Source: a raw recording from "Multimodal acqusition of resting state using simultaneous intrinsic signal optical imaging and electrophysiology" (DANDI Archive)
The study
The sensorimotor cortex of two anesthetized squirrel monkeys was recorded at rest over 35 sessions, with intrinsic signal optical imaging and a 32-channel linear electrode array at the same time, so that spontaneous blood-related fluctuations can be compared with local neural activity.

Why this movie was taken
It is one recording of that collection, not chosen for what it shows. Adult male monkey W, 6 years old, array inserted at a somatosensory site, no stimulus. Left panel: still reference photo of the surface vessels, contrast-stretched and repeated in every frame. Right panel: label-free reflectance change at 630 nm (dR/R); mid-gray is none, darker usually means more deoxygenated hemoglobin, brighter less. This is a slow, indirect sign of neural activity and does not resolve single cells. Contrast is fixed, -0.046% (black) to +0.046% (white). Harsh black-and-white speckle is likely glare, the electrode or noise. The clip covers 0 to 159 s, 160 frames about 1 s apart, each averaging 2 raw frames (512-831 of 1810, 2 Hz). The authors' processing apparently filtered the data to slow fluctuations; 0.7 px smoothing was added and no motion corrected. Spatial scale is not recorded; the view may be rotated or mirrored. The electrode recording is not shown.

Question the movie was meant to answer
Does surface reflectance change over time at rest, and if so where, how quickly and with what spatial pattern?

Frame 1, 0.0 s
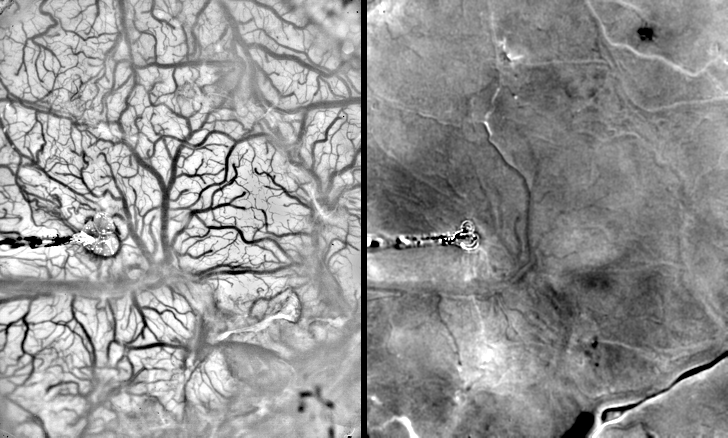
The sensorimotor cortex of this anesthetized monkey is idling without a stimulus, and its blood oxygenation is already uneven. Neurons and glia consume oxygen, capillaries deliver it, pial arteries set local inflow by dilating or constricting, and veins collect the partly deoxygenated blood. Deoxyhemoglobin absorbs 630 nm light more strongly than oxyhemoglobin, so tissue darkens when oxygen use outpaces supply or deoxygenated blood pools, and brightens when inflow washes it out. In other cortical imaging, local activity drives such changes over seconds, but vasomotion, breathing and blood pressure do too; the movie asks which spatial and temporal patterns appear at rest.

At this moment, the tissue on one side of the electrode shaft is darker than the strip between the shaft and the large trunk vessel. Across that trunk lies a bright, relatively oxygenated patch, while a darker patch sits beyond the junction where branches converge. These soft-edged domains extend between vessels, suggesting capillary-bed changes, at less than 0.05% of reflected light. The large branch joining the trunk is dark mainly along its electrode-side edge, perhaps a slender companion vessel holding more blood or more deoxyhemoglobin; elsewhere, paired dark-bright edges could also come from slight brain movement. One frame cannot tell artery from vein, show whether any domain is rising or falling, or say whether neurons drive it.

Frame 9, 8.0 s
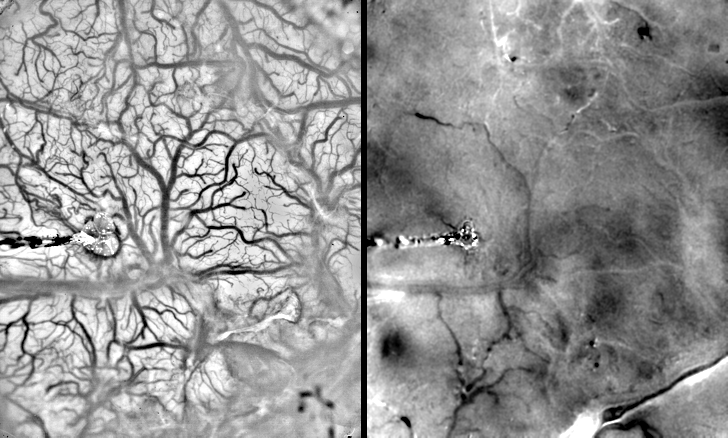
The resting cortex redistributes its blood oxygenation within seconds, and neighbouring territories change in opposite directions. Across the trunk, the bright patch fades by about 4 s, and a compact dark focus emerges by 7 s in nearby tissue that had been slightly bright. Beyond the junction, dark domains deepen and spread, while the dark tissue beside the electrode recovers mainly after 5 s. These are changes relative to the rest of the view: every frame averages to almost exactly zero, so a change shared by the whole field, such as a uniform blood-pressure swing, would be invisible here. Removing such a shared signal also introduces some opposition between regions (PMC4923135), so opposition alone does not rule out a global cause.

Branches across the trunk darken first near it, around 3 s, then farther out by 7–8 s. Two explanations remain: arterioles dilating, so more blood absorbs light, or veins carrying more deoxyhemoglobin. Darkening away from the trunk would run against flow if these are its tributaries, so I lean slightly toward arterial dilation. The compact focus could be local oxygen use or vasomotion; without the electrode trace, neither can be assigned. The large vessel at the far corner flips from dark to bright, perhaps better-oxygenated blood, but its paired edges still allow for movement.

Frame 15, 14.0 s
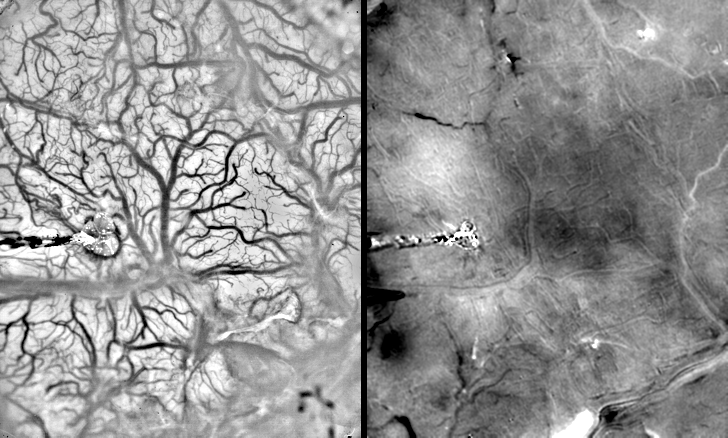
The resting cortex continues to exchange high- and low-oxygenation states between neighbours. Tissue beside the electrode, dark at first, recovers steadily and turns clearly bright by 13–14 s, probably as fresh inflow outpaces oxygen use. A thin vessel bordering it has grown dark and is darkest at 12–13 s; an artery holding more blood as it dilates would look like this while its bed is flushed. Beyond the junction, the capillary bed darkens to a peak near 11–12 s, then pales at its core while weaker darkening extends away from the trunk. This seconds-long rise and fall fits slow vasomotion or a delayed response to local activity, though the slow filtering also favours smooth swings.

The branches across the trunk begin to lose their darkness, but not in one order. One clears near the trunk while its outer stretch stays dark; in its neighbour the outer part clears slightly before the trunk end. Clearing therefore does not simply repeat the outward order of darkening, and artery and vein remain open there. The compact dark focus outlasts both branches' near-trunk darkness, so it does not simply follow their state. Relief lines return along many vessels from about 13 s, suggesting slight brain movement, so fine-vessel changes are less secure than the broad tissue domains.

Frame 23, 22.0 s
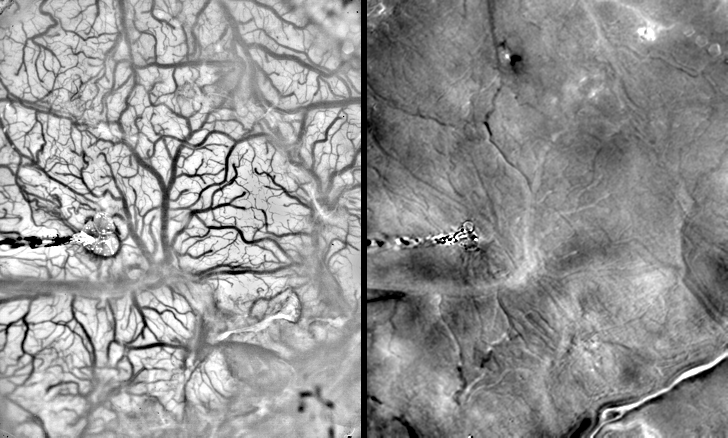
The resting cortex reverses several local oxygenation states within about 8 s, and the vessels at the junction now join in. The oxygenated tissue beside the electrode stays bright until about 17 s, then falls back to near neutral by 21–22 s. The narrow strip between shaft and trunk goes first, passing from surplus into deficit at about 15–16 s and reaching its lowest near 19–20 s. The shaft's two sides thus fall a few seconds apart. Beyond the junction, the dark domain clears near the trunk first, leaving a fading remnant farther out. The compact focus across the trunk disappears by about 19–20 s and turns bright, a reversal that fits an oscillating supply or delayed inflow.

The junction and its converging branch brighten between about 15 and 19 s, after the electrode-side tissue. If these are veins, they are probably collecting better-oxygenated blood from recovering capillary beds, though arteriolar constriction could also brighten them. Fine streaks sharpening around the junction suggest movement contributes; the corner vessel's reversal remains especially unreliable.

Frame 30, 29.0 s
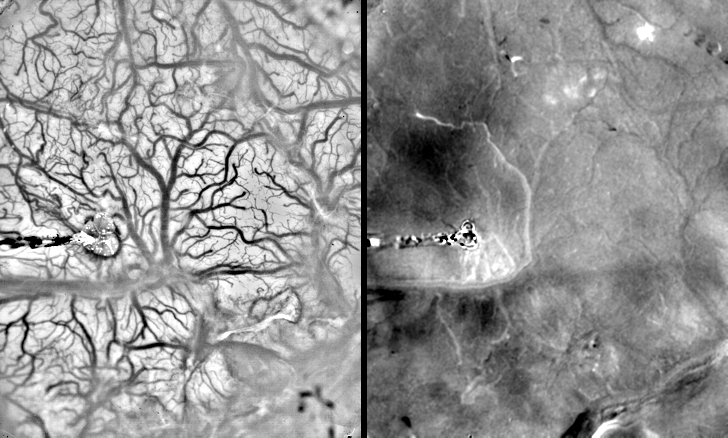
The cortex beside the electrode swings back toward high oxygenation: the strip between shaft and trunk, dark at 22 s, turns bright between 24 and 26 s, first near the shaft tip, and keeps brightening, with fine vessels there standing out. Inflow there probably now exceeds oxygen use. Across the shaft, a separate territory darkens from about 26 s into a compact focus, and the capillary bed across the trunk darkens too, so neighbours again move in opposition.

A narrow vessel brightens as one continuous line from the thin outer tributary, along the electrode-side edge of the large branch, to the trunk; only a short stretch at the bend stays dark until about 27 s. The branch itself changes little, so this is more likely a slender companion vessel than the branch's own blood. It has no dark partner on its other side, unlike the streaks around 22 s, so movement explains it poorly. It brightens beside darkening tissue. A constricting artery, holding less blood and starving its bed, would join the two changes; venous drainage from an earlier recovery would need a delay. In rat cortex, slow flow oscillations are stronger in pial arterioles than in venules (PMC5622169), which modestly favours an artery. Without the electrode trace, neural drive remains untested.

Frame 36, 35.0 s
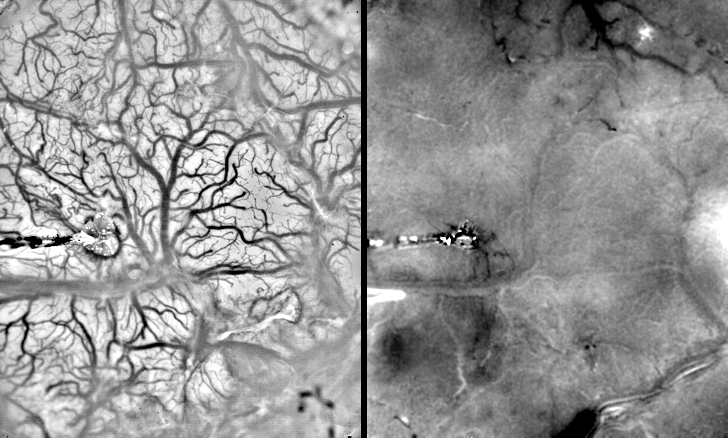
The cortex around the electrode relaxes toward its baseline oxygenation within about 5 s. The dark focus across the shaft peaks near 30 s, clears by 34 s and ends slightly bright, while the strip between shaft and trunk loses part of its excess oxygenation. The narrow bright vessel beside the large branch, with its outer tributary, fades over the same seconds as the focus. This joint decay modestly favours an arteriole that had constricted, holding less blood and starving its territory, and is now reopening, though coincident venous and capillary recovery remains possible. Fine vessels at the shaft tip flip from bright to dark by about 34 s, beyond neighbouring tissue, perhaps by refilling or carrying more deoxyhemoglobin.

Elsewhere, a compact focus across the trunk darkens to a peak near 32–33 s, then weakens. A distant branching vessel tree darkens progressively from 31 s along with surrounding tissue, consistent with arterial dilation or deoxygenated venous blood. A patch of cortex at the far edge gains a surplus that saturates from about 31 s. It rises as smoothly as the other beds, over tissue with ordinary vessels, so a real surplus is more likely than glare.

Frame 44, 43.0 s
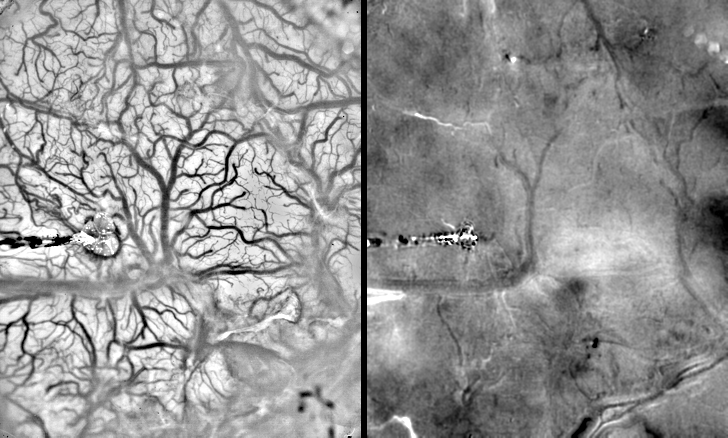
The cortex reverses several oxygenation states again, and the forked vessel entering the junction now takes part. The capillary bed next to its base brightens from about 34–36 s and is strongly oxygenated by 42–43 s. The fork's stem and both arms stay near neutral and, from about 38 s, stand out as dark lines against this brightening tissue. Inflow therefore probably exceeds oxygen use in the bed before the vessel darkens against it. That order does not suggest an arteriole that dilates first and then flushes the bed; a vein not yet carrying the bed's oxygenated blood would fit, as would a dilated artery. Tissue on the electrode side falls from surplus toward deficit after 40 s.

Across the junction, a compact dark focus emerges at 38–39 s, peaks near 41 s and weakens. The former focus farther along the trunk clears by about 38 s and its surroundings turn bright by 42–43 s, probably as supply overtakes oxygen use. The distant vessel tree fades from about 40 s, while tissue nearby stays dark, so vessel and capillary changes separate there. The far-edge bed swings from saturated surplus at 38 s to near-saturated deficit at 43 s, crossing neutral at 41–42 s. This is as gradual as the reversals in other beds and probably a real exchange of oxygenation.

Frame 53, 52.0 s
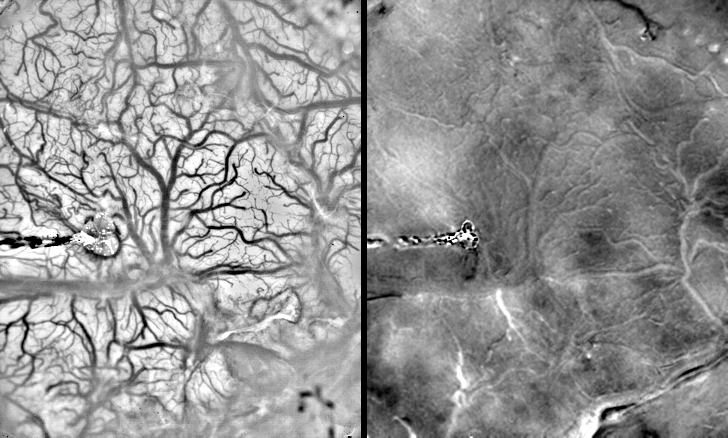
The cortex around the junction gives up its oxygenation surplus while the electrode side gains one. The bright capillary bed beside the forked vessel fades after 46 s, and a dark focus forms there by 49–50 s. The fork's dark contrast fades with the tissue at its base and about 2 s after the middle of the bed. So short a lag, in a contrast that depends partly on the tissue around it, does not settle whether the fork supplies or drains this bed. Between 50 and 52 s tissue across the shaft turns bright while the strip toward the trunk darkens, again out of step.

Across the trunk, a branch and its outer tree darken to a peak near 46–48 s, but clearing begins at the outer end and reaches the trunk end last. This departs from the outward clearing noted earlier in this branch and could be fresher venous blood draining inward, or arteriolar constriction. A neighbouring branch brightens from its trunk end at 49–50 s. Widespread relief lines by 52 s suggest movement contributes to fine-vessel changes.

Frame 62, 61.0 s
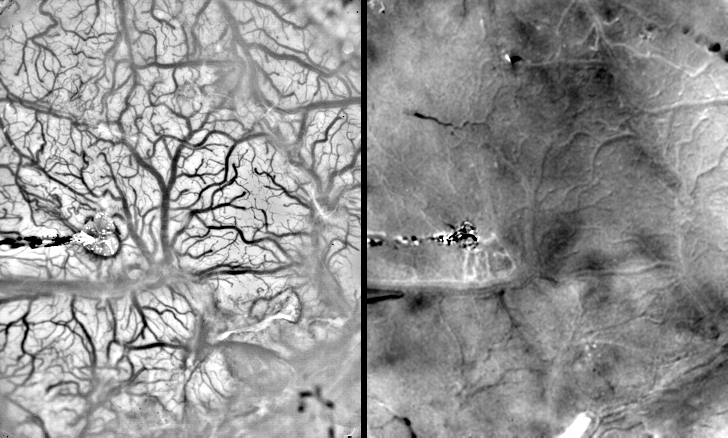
The cortex reverses oxygenation in several territories. Tissue across the shaft stays oxygenated until about 56 s, its surplus drifting away from the fork, then relaxes. Tissue between that surplus and the fork falls into deficit, deepest near 55 s, while the narrow vessel along the fork's electrode-side arm and stem stands out bright from about 54 s. Much of this contrast comes from the darkening around it. A constricted artery beside underfed tissue would look like this, as would well-oxygenated venous blood from the surplus; the fork's other arm changes less. By 60 s the thin outer tributary leading toward this arm has turned from bright to dark, perhaps refilling.

The strip between shaft and trunk, dark through 56 s, recovers only to neutral by 60–61 s, with vessels and tissue at its shaft-tip end turning bright. It thus rises as its neighbour falls. The compact focus beside the fork recovers by 55 s, but new dark foci form at the fork's base and along the junction branch by 60 s, so low oxygenation returns in a shifted pattern. The far territory brightens broadly from 58 s as the tissue at the fork's outer end darkens, probably through separate local supply or demand. Movement is among the largest of the recording at 52–55 s, so fine-vessel detail is less secure.

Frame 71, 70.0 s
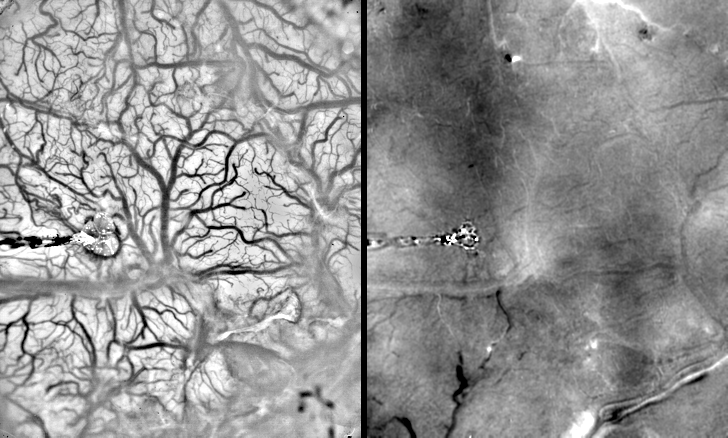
The cortex moves its oxygen surplus from the electrode side to the junction, and the forked vessel takes part again. Tissue across the shaft brightens to a compact peak near 66–67 s, then shrinks, while a broad dark territory grows from its outer margin into a band beside the fork by 70 s. The thin tributary bordering this tissue is darkest at 63–64 s, about 3 s before the surplus peaks. Similar leads came before the surpluses at 16 and 54 s, which fits an artery dilating and then flushing its bed.

The fork's stem and far arm brighten by 64 s, stay bright to 68 s, then fade. The tissue around that arm is still dark when brightening begins, which counts against simple late venous drainage. Yet its later recovery argues against a constricted feeding arteriole, so the fork's identity stays open. The dark focus at its base shrinks and clears by 70 s, as junction tissue brightens.

Across the trunk, one branch darkens in its outer half from 66–67 s, but its trunk end stays slightly bright; the darkening near the trunk by 70 s belongs to the neighbouring branch. These look like separate changes in two vessels, so they do not show blood passing inward along one vein.

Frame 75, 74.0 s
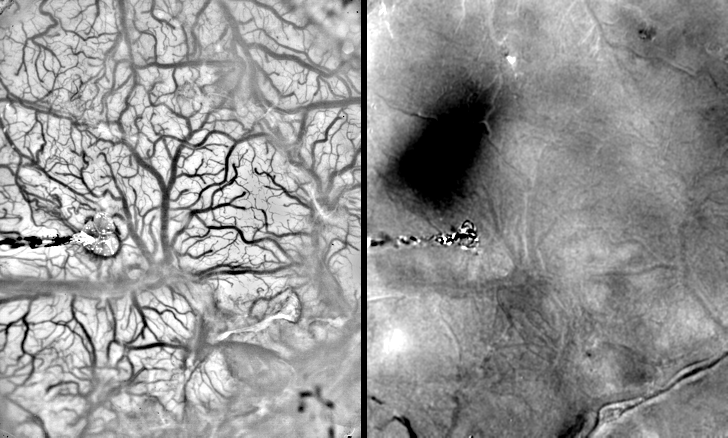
The cortex across the shaft abruptly develops its largest oxygen deficit so far. The diffuse dark band condenses into an oval focus between 71 and 72 s, which reaches the contrast limit and then expands more slowly to 74 s, while the band's outer part recovers and the centre of the deficit drifts away from the fork. Because the signal is clipped here, as in some smaller earlier patches, its true peak is hidden.

A local burst of synchronous neural activity, raising oxygen extraction before inflow catches up, is my leading guess. In squirrel monkey area 3b, touch darkens the 630 nm signal from about 0.75 s, with a peak near 3.25 s, by a few hundredths of a percent (PMC5041163), similar in speed and of an order that would fill this display. Focal arteriolar constriction could look similar, but the thin tributary bordering this bed brightens only faintly beforehand, so visible constriction there does not match the deficit's size. Only the electrode trace could help separate the two.

Fine vessels between the focus and the junction darken from about 72 s, after the tissue, probably as veins carrying away deoxygenated blood. The junction itself loses its surplus and its lower side darkens. Across the trunk, a compact bright focus appears by 72 s and strengthens, while the dark branch nearby largely clears.

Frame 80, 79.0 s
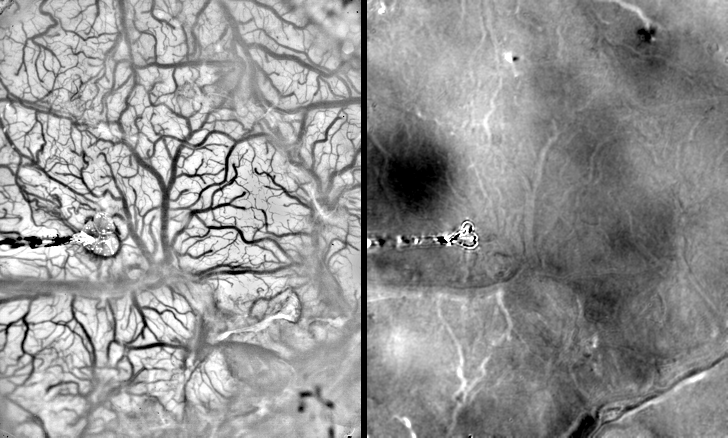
The strong oxygen deficit across the shaft travels away from the fork. It leaves its end farthest from the shaft after 75 s, rounds up by 78 s and has lost about half its area by 79 s, while its centre has shifted by roughly a tenth of the view's width toward the edge. The vacated tissue turns mildly bright, so inflow there probably now exceeds oxygen use. A local activity burst followed by delayed inflow would give this order at each point, and so would an arteriole reopening after constriction; the shift means that whichever process acts reaches neighbouring cortex a few seconds later.

Fine vessels between focus and junction lose their darkness by about 77 s, and some turn bright by 79 s. Following the tissue both into and out of deficit strengthens the case that they are draining veins.

Across the trunk, two branches brighten from 75–76 s. One does so first and most strongly in its outer half, which would fit better-oxygenated venous blood moving inward; the other brightens along its whole length together, so the sequence is not general. The nearby bright focus meanwhile fades. Beyond the junction, tissue darkens from about 77 s, and the strip beside the shaft turns from bright to dark at about 75 s, so recovery is local.

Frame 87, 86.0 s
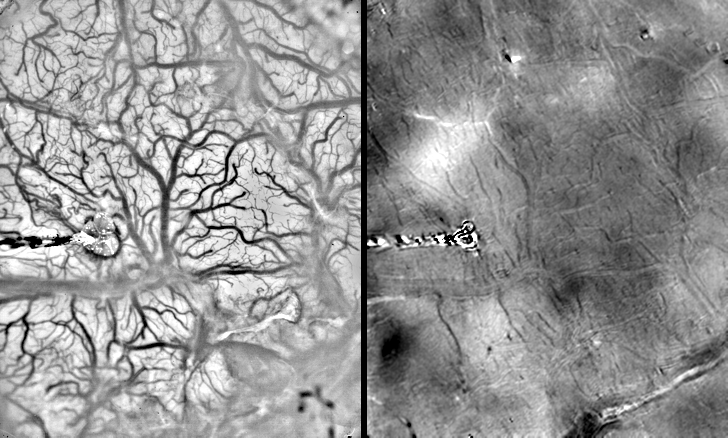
The oxygen deficit across the shaft reaches the edge of view and a surplus follows it along the same path. From 80 to 82 s the dark zone sits at the edge, while tissue where the deficit began becomes so oxygenated that the signal clips. The surplus is largest near 82 s, then fades while extending into the former focus; the edge deficit largely clears by 86 s. A deficit trailed by a surplus could be a travelling vasomotor wave or activity spreading through cortex with delayed inflow following. Slow filtering could add a rebound at one place, but it cannot make the front move. The thin tributary at the surplus's margin turns bright and stays so as the tissue fades, either as a vein draining it or as an artery narrowing again.

Beyond the junction, a separate deficit deepens to 81–82 s, then weakens. Across the trunk, the bright branches fade by 81–82 s and both darken by 84 s, along most of their length; a compact dark focus then forms where the bright focus had been. Widespread relief lines from 84 s suggest movement, so the darkening of these vessels and of the fork is less secure.

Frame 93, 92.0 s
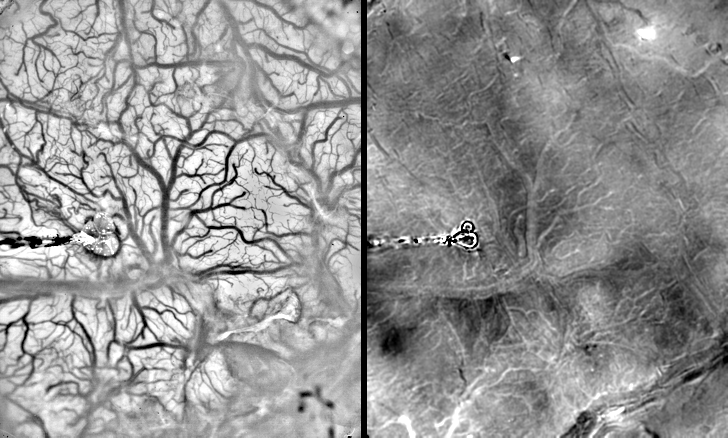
The cortex across the shaft finishes its deficit-surplus cycle, while vessels over much of the surface come to stand out brighter than the tissue between them. The oxygenation surplus there fades to near neutral by 91–92 s. The thin tributary at its margin remains distinct through 90 s and fades by 92 s, slightly after the tissue. That delay would suit a draining vein, but before the earlier swings this vessel changed ahead of the tissue, so its identity is not settled.

From 88–89 s the fork's stem, arms and many neighbouring fine vessels brighten against their surroundings, as do outer branches across the trunk. Tissue between fork and shaft darkens, as does a band across the trunk that had been bright at 86 s. Shared timing across separate trees argues against local venous drainage. Fine vessels everywhere lose contrast at once, the strongest such change in the recording, so a slight focus shift as the brain moves toward or away from the camera is at least as likely as lower pial blood volume.

The compact dark focus across the trunk holds to about 90 s, then shrinks; its deficit is resolving as the neighbouring band's deepens.

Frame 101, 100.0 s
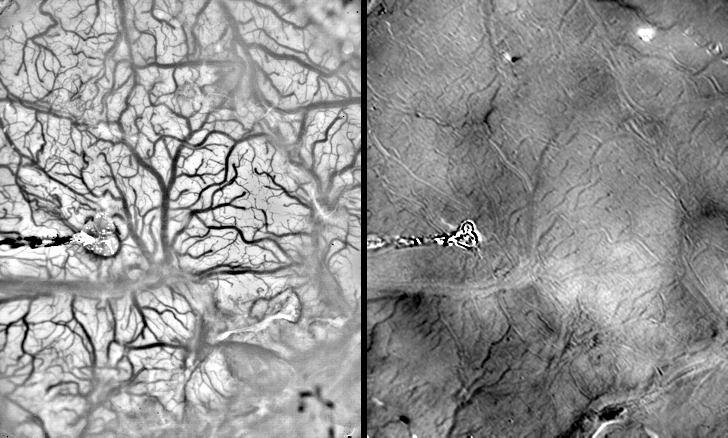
The cortex reverses the widespread vessel brightening, as separate vessel trees darken within a few seconds. Across the trunk, two branches darken from about 93 s and are darkest at 95–98 s. The outer half of one leads its trunk end by 1–2 s, while the other darkens nearly all along its length together. The second then clears near the trunk first, and the outer tree stays dark to 99–100 s. Darkening and clearing thus do not share one direction, so neither outward arterial dilation nor inward venous drainage is favoured. The fork also turns dark by 95–97 s and fades by 100 s. Solid dark branches suggest a real rise in blood content or deoxyhemoglobin, although the rebound from the field-wide brightening, which a focus shift could also produce, probably adds to it.

The capillary beds diverge. The dark territory beyond the junction becomes broadly oxygenated by 95–97 s and stays so, probably as inflow exceeds use. The compact focus across the trunk clears by 95 s, but tissue around the outer branches darkens to a low near 97–98 s and stays dark, so blood volume or oxygen extraction there probably rises too. A new dark focus appears at the far edge from about 97 s. Relief lines sharpen by 95–97 s, so fine-vessel detail is less secure.

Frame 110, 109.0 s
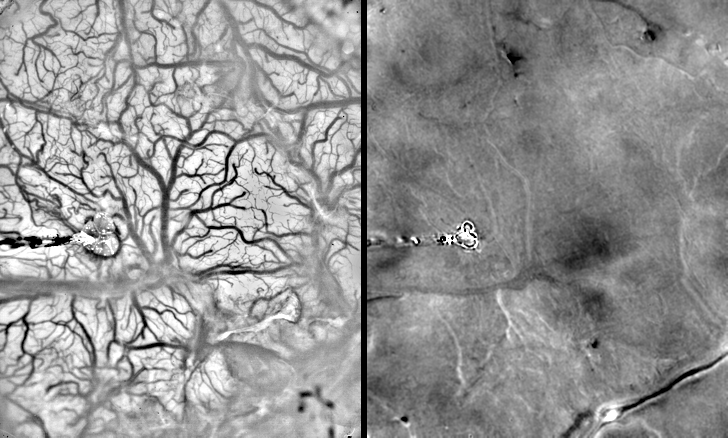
The cortex beyond the junction spends its oxygenation surplus and swings into deficit, while tissue across the trunk recovers. Beside the fork's base, the bright capillary bed fades by 106 s; a dark focus then condenses within about 3 s, with a smaller one across the junction branch. Deficits formed around here before, so this bed may be prone to recurrent bursts of oxygen use or vasomotion.

Across the trunk, dark tissue around the outer branches tightens into a focus by 103-104 s and clears mainly after 106 s. The branch nearest the junction brightens from its trunk end first, its outer part remaining dark until about 106 s. This outward order again favours an arteriole narrowing after dilation, and argues against drainage from the outer focus. Relief lines have largely faded, so movement explains it less well.

The trunk and junction turn from bright to dark by 106-108 s, after the tissue across the trunk was darkest, perhaps as a vein carrying its deoxygenated blood late. The fork's faint brightening shows that these vessels do not change together.

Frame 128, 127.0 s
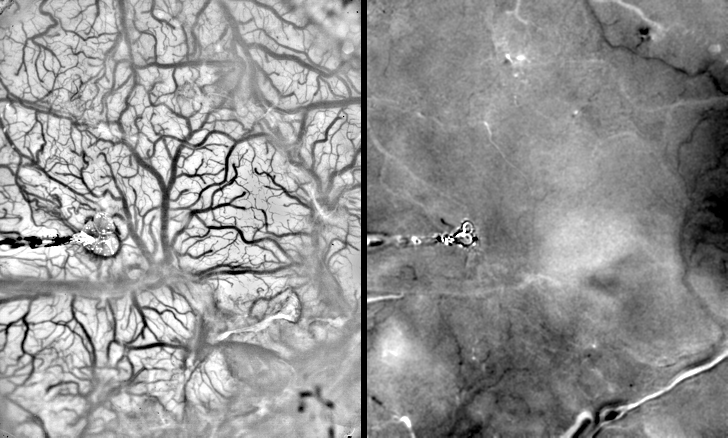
The cortex on either side of the distant vessel now trades oxygenation in near-opposite phase. The far-edge bed is in deficit by 112 s and clips at 114–115 s. A surplus grows beside it as the deficit retreats, clipping at 121 s, and a broader deficit has replaced it by 127 s. Tissue between this vessel and the fork does the reverse: its focus clears, it turns bright at 115 s, dark at 121 s and bright again at 127 s. One cycle takes roughly 12 s, or 0.08 Hz, within the band that dominates arteriolar flow oscillations in rat cortex (PMC5622169). It also lies close to the fastest change that the filtering leaves in this recording, about 0.1 Hz, so the period itself may be partly imposed. Adjoining arterial territories dilating and constricting alternately is my guess; alternating neural activity remains possible. At 127 s the deficit stops near the vessel and contains solid dark branches, as a real vascular territory would.

Across the trunk, the branch nearest the junction is brightest by 113 s and its neighbour near the trunk by 120–121 s; both then fade. A separate compact deficit, clipped at 113–116 s, becomes a surplus. Relief lines at 112–115 and 121–124 s make fine-vessel changes less secure.

